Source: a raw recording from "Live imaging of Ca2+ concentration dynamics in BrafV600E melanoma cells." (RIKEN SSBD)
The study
The authors ask what triggers Ca2+ transients in mouse tumour cells, used as a proxy for prostaglandin E2 secretion. Cultured parental or Tbxa2r-knockout (no thromboxane A2 receptor) melanoma cells were filmed in sequence in six dishes as medium and then thromboxane receptor agonists were added.

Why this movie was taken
It is a medium-only control in knockout cells, one recording of the series, for comparison with agonist additions and parental cells. Cells are serum-starved and express GCaMP6s; wide-field, 40x. Left: GCaMP6s in grey (brighter when cytosolic Ca2+ rises), fixed contrast, gamma 0.7. Right: dF/F of the same field, black (0) through red and yellow to white (1 or more). F is each pixel's 20th percentile over the movie, background included; field-wide brightness changes were subtracted. Movement and focus shifts also appear in dF/F; a rise lasting the whole movie does not. 19 frames, about 10 s apart (4 s exposure), 0 to 183 s; 0.568 µm per pixel; binned and lightly smoothed. The moment of addition is not recorded (inferred: around the start). Whether "KO2" means a clone or a dish is not stated.

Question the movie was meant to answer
Does Ca2+ change in knockout cells given medium alone, and if so where and when?

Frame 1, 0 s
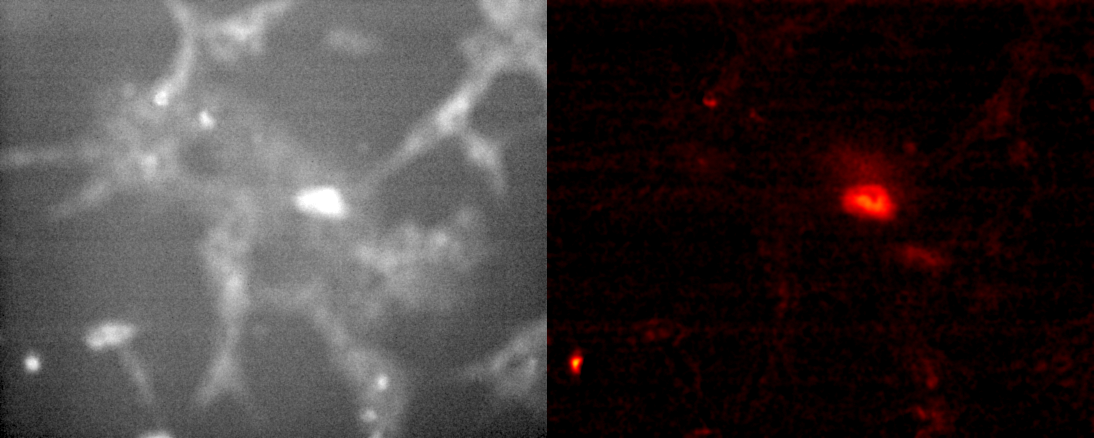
These are BrafV600E melanoma cells, spread into a sparse network of branched bodies and long, touching processes, and GCaMP6s in their cytosol reports free Ca2+. In cells generally, pumps keep resting Ca2+ low. Gq-coupled receptors, including the thromboxane A2 receptor, can raise it through phospholipase C and IP3, which opens ER stores. Ca2+ can then activate cytosolic phospholipase A2, freeing arachidonic acid for prostaglandin E2 synthesis, which is why transients serve as a proxy here. These cells lack the thromboxane receptor, so the control asks what Ca2+ activity remains with medium alone, whether spontaneous or evoked by other routes, such as ATP released by fluid flow.

Most of the network is near its own baseline, with dF/F close to zero along bodies and processes. One compact cell at the network's centre stands out, with dF/F roughly half-maximal, so its Ca2+ is probably above its later low level. Its sheer brightness could also reflect thickness or high GCaMP6s content, and movement or focus could contribute to dF/F. A fainter rise marks part of a neighbouring spread cell, while the glow around the compact cell may be out-of-focus light. With no earlier frame, I cannot tell whether these signals are starting or fading, or whether medium caused them.

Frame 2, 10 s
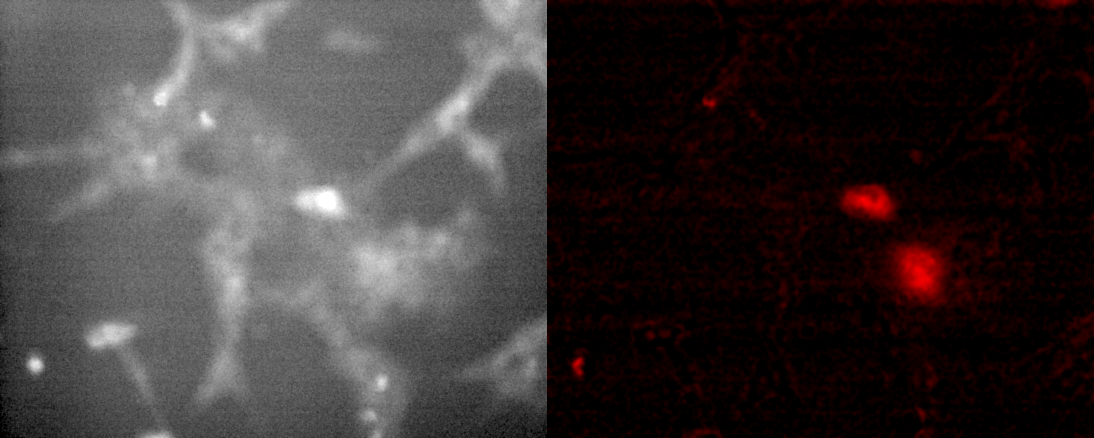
Most of the attached knockout network stays near its own baseline, and the one large new signal is probably not a Ca2+ transient in it. A broad glow, about 21 by 28 µm with dF/F around a third of full scale, now lies over the spread cell beside the compact one. It is smooth and blurs over that cell's bright and dark texture, as light from a rounded cell floating above focus would. The glow that lay beside the compact cell at 0 s has gone from there, so both may be the same body, carried about 65-70 µm by moving liquid. A real transient in the spread cell, from ER store release or entry without the thromboxane receptor, is not excluded. It should fade in place, whereas a floating cell should move on.

The compact cell is declining but still above its baseline. Roughly half of its fall since 0 s can be explained by the overlying glow leaving. The rest is consistent with pumps clearing Ca2+.

Elsewhere the cells stay quiet, so there is no shared response to medium over this interval.

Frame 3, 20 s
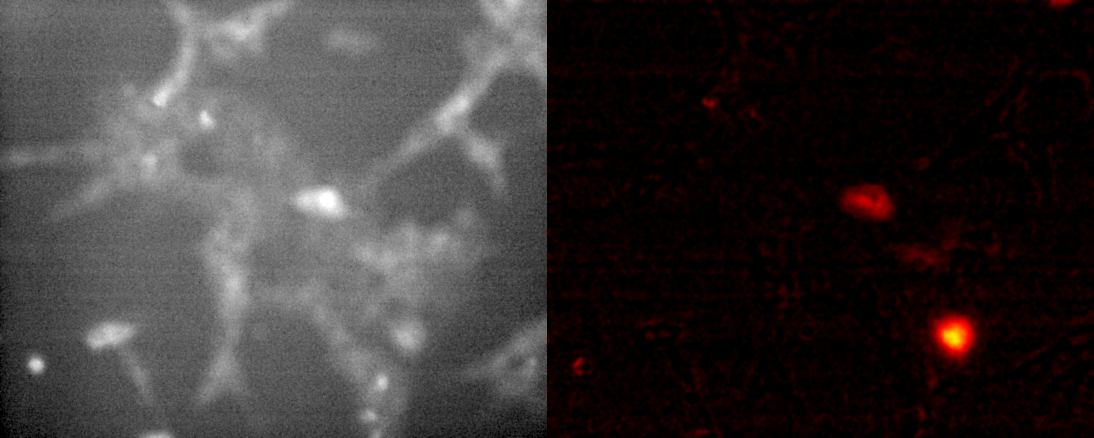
The bright event is now best explained as a loose, rounded cell drifting down into focus, not a Ca2+ transient in an attached cell. The broad patch over the spread cell has almost vanished, and a smaller, sharper round signal has appeared about 40 µm away, where no distinct body was visible at 10 s. Its dF/F is roughly twice the patch's in about half the area, as if the same light had been concentrated. The glow beside the compact cell at 0 s lies back along the same line, so it was probably this cell too, higher above focus.

A rounded cell firing, perhaps triggered by ATP from its neighbour, remains possible; that cell should stay put as its signal decays, whereas a drifting one should move on.

A faint strip persists along the spread cell's edge, so a weak Ca2+ rise may remain there. The compact cell dims slightly in place, consistent with slow Ca2+ clearance. The rest of the network stays quiet.

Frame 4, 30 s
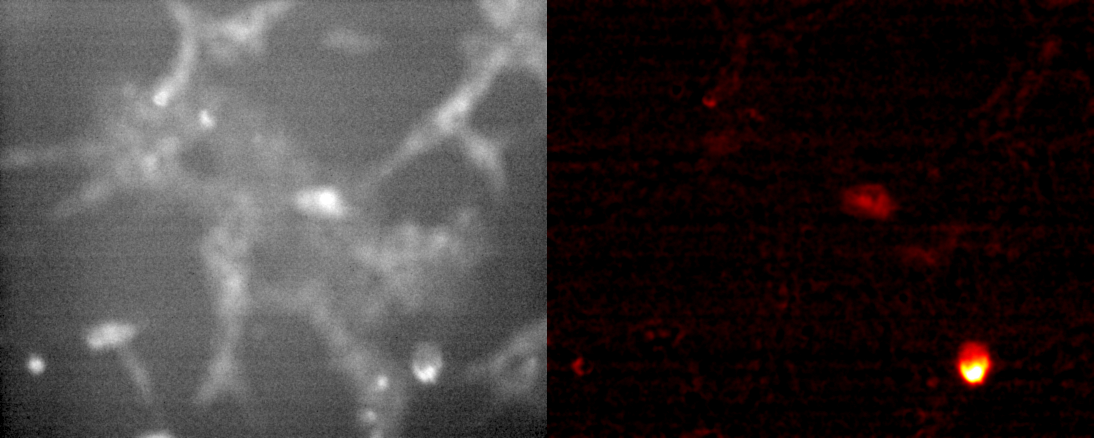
The loose-cell reading now holds: the rounded cell has moved on, about 20 µm further along roughly the same path, leaving no signal where it was at 20 s. A cell firing in place would have faded there. It travelled about half as far as in the previous interval and looks sharper, as expected of a cell settling into the slower liquid near the dish; flow dying away after the dish was disturbed would look the same. Its saturated dF/F comes mainly from a bright cell entering empty background, so it does not measure a Ca2+ rise.

In focus, GCaMP6s is concentrated in a cap on one side with a dimmer remainder, perhaps cytoplasm pushed aside by a nucleus or vacuole. It may be a detached or dying cell, but its Ca2+ level cannot be read.

The compact cell stays in place and dims slightly, still consistent with slow Ca2+ clearance. The spread cell keeps its faint strip. One weak patch, with dF/F below a tenth of full scale, is new over the spread cell on the far side of the network, and could be a small Ca2+ rise or another body out of focus. Otherwise the attached network still shows no clear response to medium.

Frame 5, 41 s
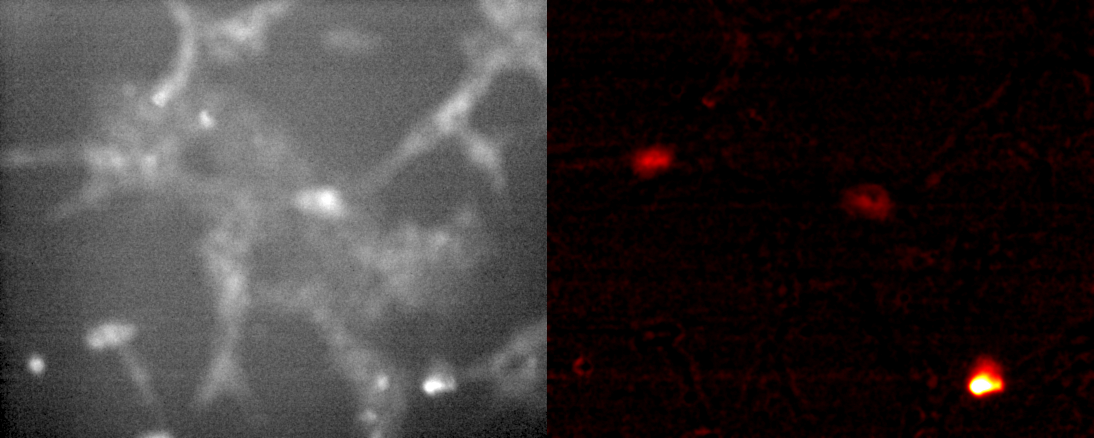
A new GCaMP6s rise appears over the spread cell on the far side of the network, where a long process joins its body. A patch about 20 µm long and 11 µm wide, lying along the process, reaches roughly a third of full scale while the process keeps its outline. This could be a local Ca2+ transient in an attached knockout cell, from store release or entry without the thromboxane receptor. The loose cell urges caution: at 30 s a weak smudge lay about 40 µm away over the same cell group, and it has gone, so a second drifting cell is possible. It is less likely, because it would have had to travel across the path on which the loose cell is being carried. A transient should fade in place; a drifting cell should move on.

The first loose cell has advanced only about 10 µm and its bright cap has broadened, as expected if it is slowing near the dish and turning or deforming. The compact cell keeps dimming in place, and the other spread cell's faint strip has almost gone, so any Ca2+ rise there is over. Medium still evokes no network-wide response.

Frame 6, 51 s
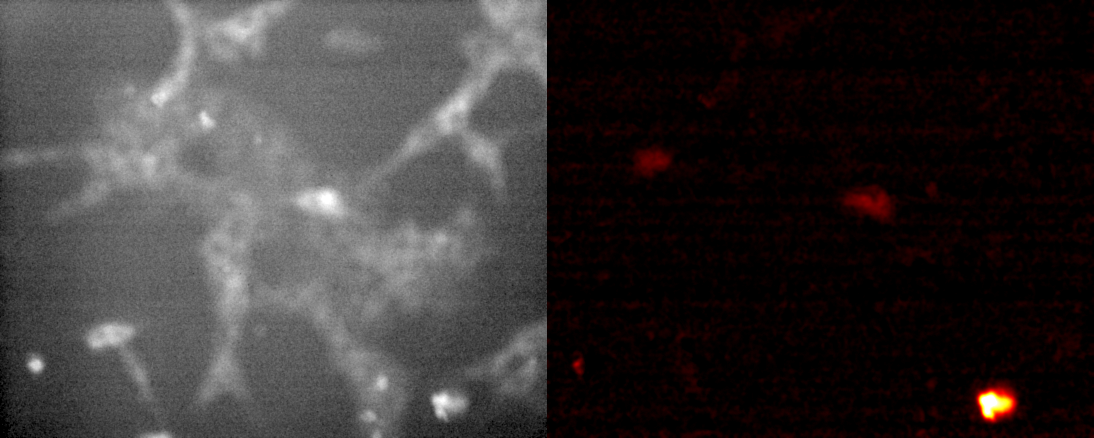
The patch on the spread cell, where the long process joins its body, now looks more like a local Ca2+ transient: its dF/F has dropped by roughly half while staying in place, with no trail to either side. A second drifting cell should have moved on, though one sinking or rising straight through focus is not excluded. Decay over about 10 s fits Ca2+ being pumped back into the ER and out of the cell, with GCaMP6s's slow unbinding prolonging the signal. The rise has not spread along the process or into touching cells, so probably only a small region released or admitted Ca2+, without the thromboxane receptor.

The loose cell has moved another 12 µm or so, no less than in the last interval, so my idea that it was still slowing toward rest is weakened; flow is probably carrying it. Its bright part now looks lobed, perhaps from turning or blebbing.

The compact cell stays slightly raised with little further decline. The rest of the network remains quiet.

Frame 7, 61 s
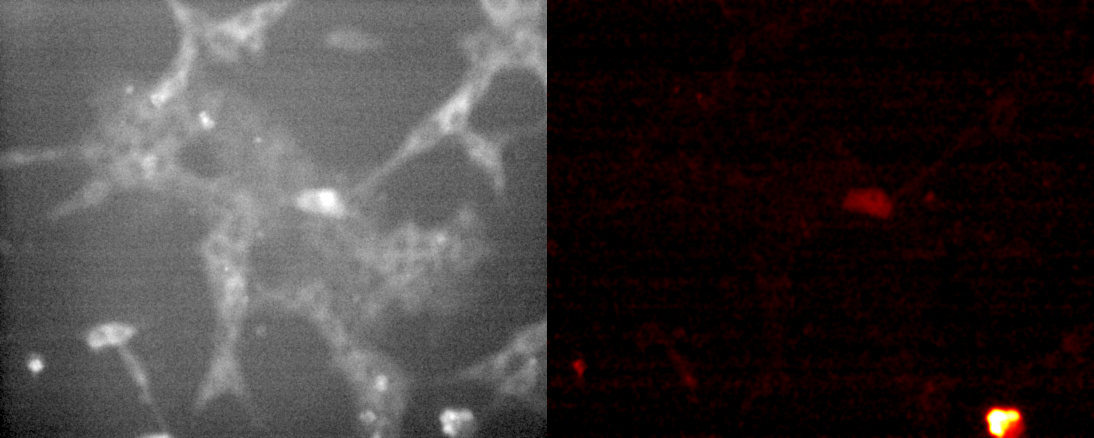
The attached knockout cell has finished its local event: the patch where the long process joins its body has returned to baseline without appearing elsewhere. Appearing, halving and vanishing in one place over about 20-30 s supports a brief Ca2+ transient cleared by pumps, although an object passing straight through focus still cannot be excluded. Neighbouring cells did not follow, so no Ca2+ wave is being relayed through the network.

The compact cell is no longer declining; its dF/F is slightly stronger and more even. Faint dF/F also picks out several processes and cell bodies at once, while the cells look crisper. A small focus shift would explain both, so I would not call this a weak shared Ca2+ rise unless it grows.

The loose cell has moved roughly another 10 µm along its path, so flow is probably still carrying it. GCaMP6s now shows several bright lobes around a darker centre, compatible with blebbing in a damaged cell, or simply rotation and sharper focus.

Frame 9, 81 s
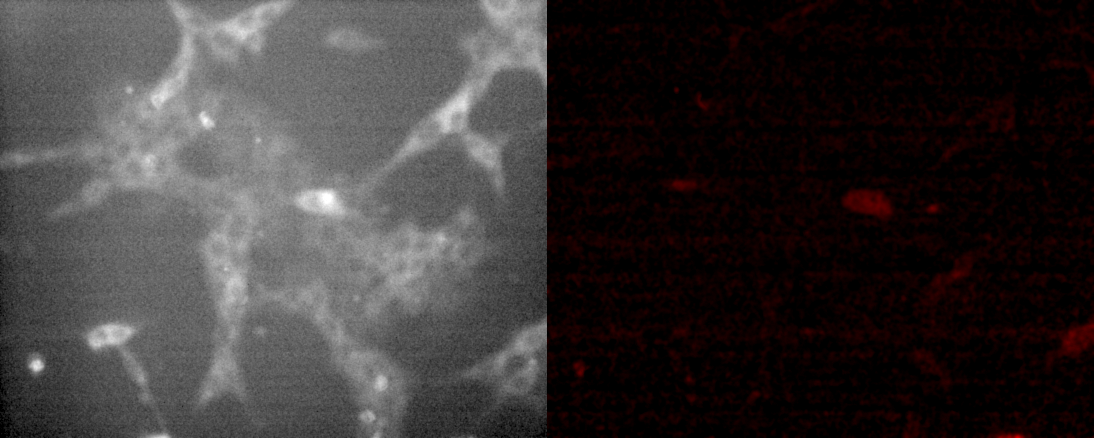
A spread knockout cell at the edge of the field, about 60 µm from the loose cell's path, is probably raising its Ca2+ slowly. GCaMP6s there was barely above baseline at 61 s and has climbed in place over 20 s to roughly a tenth of full scale across the visible cell body, while its outline holds still. The extra light follows the cell's own bright and dark pattern, as expected when its cytosol brightens; a loose cell overhead would cast a smooth haze. The cell that touches it, with the dark nucleus, does not follow. Gradual entry or store release without the thromboxane receptor would fit. Sharper focus since 61 s could add a little, but other cells that sharpened did not brighten this much.

Two weak patches on other spread cells and one in the cell cluster across the network are new at 81 s, too faint and brief to call transients. The faint dF/F along several processes at 61 s has mostly faded rather than grown, which favours a focus shift over a shared Ca2+ rise.

The compact cell has dimmed slightly again, and the loose cell has almost drifted out of the field. Most of the network remains quiet.

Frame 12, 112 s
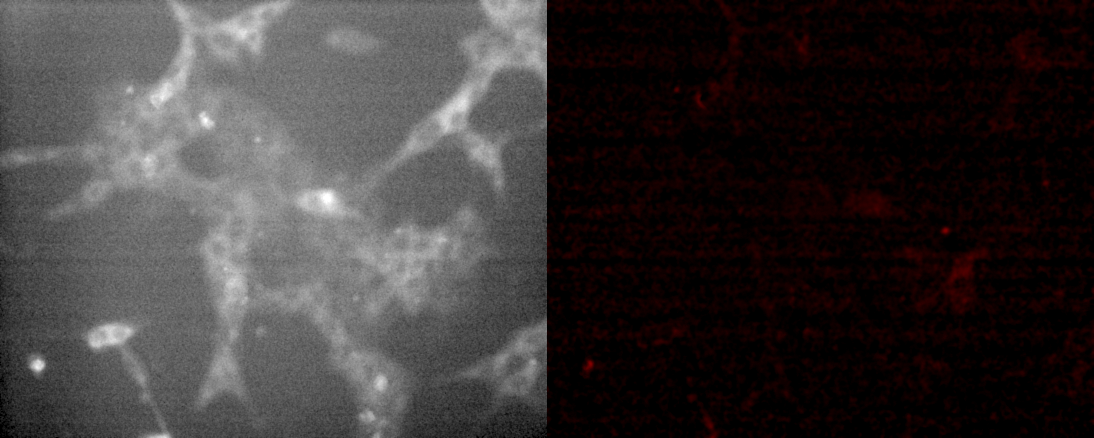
The spread knockout cell at the edge of the field has completed a slow Ca2+ transient. Its GCaMP6s signal peaked near 92 s at about a seventh of full scale, weakened by 102 s and is almost back to baseline at 112 s, without shifting position. This argues against a drifting cell and fits Ca2+ entry or store release followed by pumping, without the thromboxane receptor. The visible event lasted roughly 40-50 s, longer than the local event where the long process joins its cell body.

In the cell cluster, a weak rise is emerging: the streak at 81 s had faded by 92 s, but a patch returned at 102 s and now fills an angular area about 20 µm across, with short arms, like part of a spread cell. It may be a second small release in the same cell, though dF/F is only about a tenth of full scale.

The compact cell has dimmed to near its low level, consistent with continued Ca2+ clearance, and the loose cell has left the field. Other faint patches come and go. Activity thus remains scattered and unsynchronised, more like spontaneous signalling than a shared response to medium.

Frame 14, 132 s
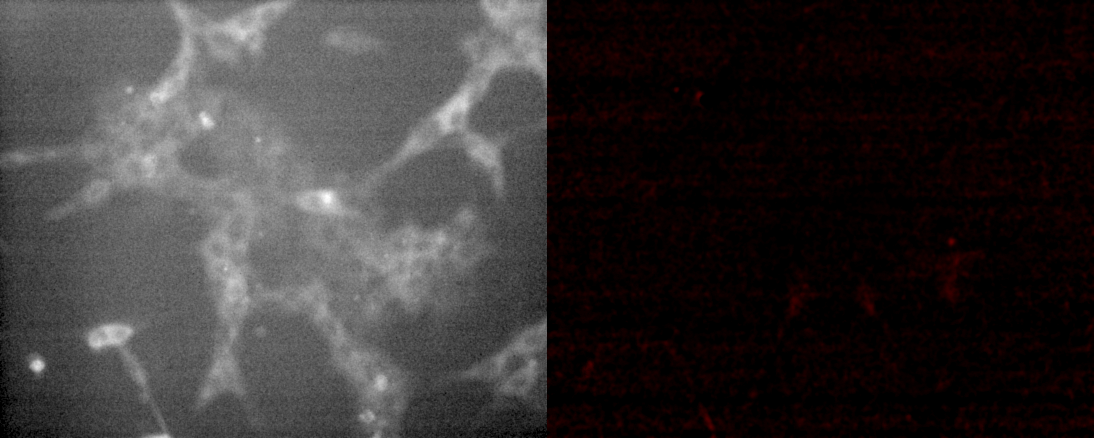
The knockout cell in the cluster is clearing its weak Ca2+ rise rather than building it into a full transient. GCaMP6s fell to around half its 112 s level by 122 s and then changed little, leaving a narrow remnant in the same area. That fits a small release or entry met by pumping, although at this amplitude a slight focus or shape change is still possible. The compact cell has now lost its remaining excess, ending a decline of about two minutes.

Two faint patches are new at 132 s, about 40 µm apart, at the two ends of a thin bridge between neighbouring cells. Signalling across that contact is possible, but a small shift of the bridge would look similar; a true rise should grow or fade in place.

The thin process of the isolated cell brightened along a narrow streak at 122 s and has since weakened, probably from sideways movement. A tiny spot beside the cluster barely moved to 122 s and then advanced about 6 µm. It has travelled nearly 30 µm since 61 s in much the same direction as the loose cell, so it is probably a particle or vesicle carried by the same flow, not a fixed Ca2+ release site. At 132 s no attached cell exceeds about a tenth of full scale.

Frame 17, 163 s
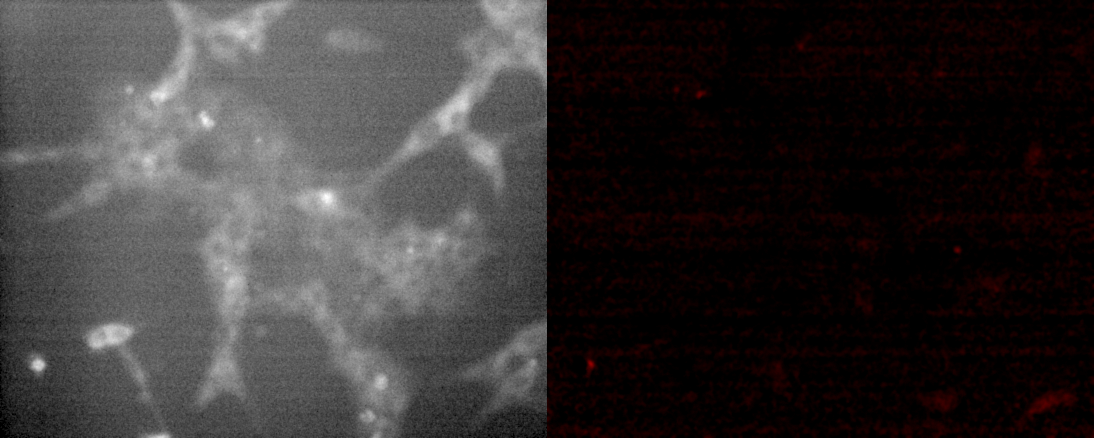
Small, local events continue in the attached knockout cells. At the spread-cell end of the bridge, GCaMP6s rose in place to roughly a tenth of full scale at 142 s, then decayed almost to baseline by 163 s. That fits a small Ca2+ release or entry cleared by pumps. The patch at the other end had gone as this one grew, so nothing here shows a signal relayed across the contact.

The strongest new event lies along the outer margin of the spread cell near the field's corner. A small streak at 142 s became a crescent about 27 µm long at around a third of full scale by 152 s, and has since lost about two-thirds of its dF/F in place. The crescent fills a thin, dim sheet of cytoplasm with a concave free edge that was already faintly visible, while the cytoplasm around the nucleus barely brightens. That supports a local Ca2+ rise in a lamella, of this cell or of one lying under it, more than a loose cell drifting past. The sheet briefly thickening or sliding is not excluded.

Another faint patch is new on a neighbouring cell's margin. Most cells stay quiet and unsynchronised.

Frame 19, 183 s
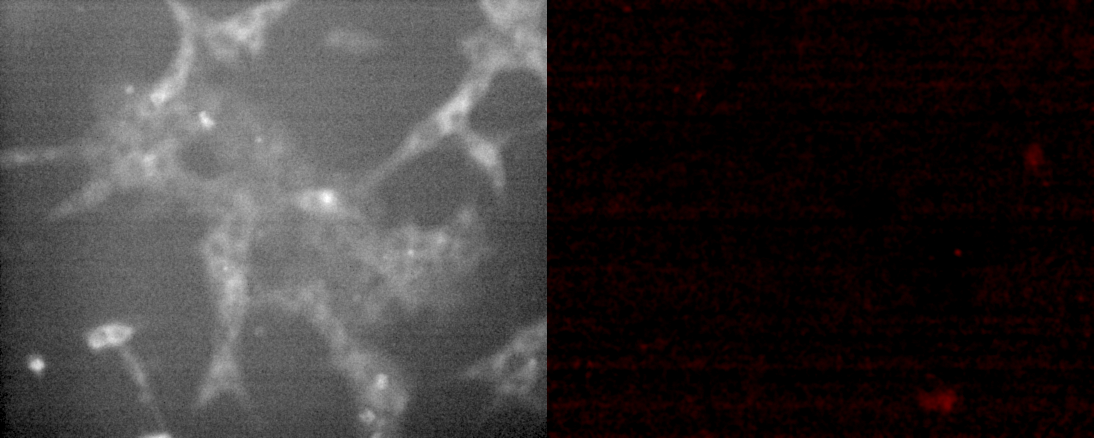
One knockout cell is again raising Ca2+ locally as the recording ends. Along the margin of the cell holding two bright round bodies, the faint patch of 163 s had faded by 173 s, then returned in place at 183 s over about 20 µm, at roughly an eighth of full scale. It lies within the cell's outline. Two brief releases or entries separated by pumping would fit, but edge movement or an out-of-focus loose cell remains possible, and its decay is not recorded.

The crescent on the corner cell was gone by 173 s, completing a rise and fall of about 30 s that left no trail. The end of the bridge brightened weakly once more at 173 s and faded again. A weak patch on the short branch of the opposite cell, just under a tenth of full scale, persists and strengthens slightly, either a slow Ca2+ rise or a small shift of the branch.

Across this recording, knockout cells given medium show sparse, local, unsynchronised candidate transients, with no field-wide wave. These probably arise spontaneously and do not require the thromboxane receptor, although without a pre-addition period I cannot exclude that medium influenced them.

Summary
In these BrafV600E melanoma cells, GCaMP6s reports the balance between Ca2+ entry or ER release and removal by pumps. The knockout cells lack the thromboxane receptor, but other receptors, channels or spontaneous store release could still raise Ca2+. Most of the attached network stayed near baseline. One compact cell was brightest at 0 s and dimmed in place over about two minutes, consistent with slow Ca2+ clearance. A rounded loose cell passed over the network, probably as an out-of-focus glow at 0-10 s, came into focus around 20-30 s and left after 81 s; its saturated dF/F is movement. It slowed from about 40 µm to about 10 µm per 10 s, as it would if liquid motion were dying away or if it were settling near the dish. Small candidate transients came and went in place: beside a long process (41-61 s), in a cell at the field's edge (about 71-112 s), weakly in the cluster (102-132 s), at one end of a bridge (142-163 s) and along the corner cell's margin (142-173 s). Another margin was raised at 183 s, as recording ended. No wave crossed the network.

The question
Yes, probably: Ca2+ changes in a few knockout cells, weakly, locally and at different times, with no shared response to medium. The movie answers this partly. The best full rise and fall is the edge cell peaking near 92 s, at only about a seventh of full scale, because its light follows the cell's own structure. The strongest brief events in attached cells reach about a third: beside the long process at 41 s and along the corner cell's margin at 152 s. The compact cell is raised from 0 s and near baseline by 112 s, but its first value includes light from the loose cell, and its rise was not recorded. The cluster at 112 s and the margin at 183 s, near a tenth, are weak candidates. The strongest dF/F, from 20 to 71 s, is the loose cell and should be excluded, as should the 10 s patch. In another recording of the series, a parental cell with nothing added fired a far stronger transient lasting about 40 s, so single-cell transients need no addition. Without a pre-addition period, spontaneous and medium-evoked events cannot be separated here; this movie alone cannot compare genotypes.

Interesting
1. The compact cell's decline far outlasts the other events. It may clear Ca2+ slowly, or be stressed or rounding up. The decline is clear, its cause uncertain; other bright bodies fade much less, so bleaching alone is unlikely, though focus also changed around 61 s. A ratiometric Ca2+ sensor, a viability dye and a longer baseline would test this.

2. Several candidate transients stay within about 20-30 µm of a cell margin or process base. At the corner cell, the thin margin brightened while the cytoplasm around the nucleus hardly changed. They could be local entry or store release that does not reach the whole cell. Confidence is low to moderate, because edge movement and loose cells can mimic them. Faster confocal imaging with a Ca2+-insensitive reference, Ca2+-free medium and store depletion would separate these.

3. One attached cell holds bright round bodies that persist throughout. They could be engulfed cell debris, GCaMP6s aggregates or overlying fragments. Their persistence is clear, their identity a guess. Confocal z-stacks with membrane and lysosome dyes would show whether they lie inside the cell.

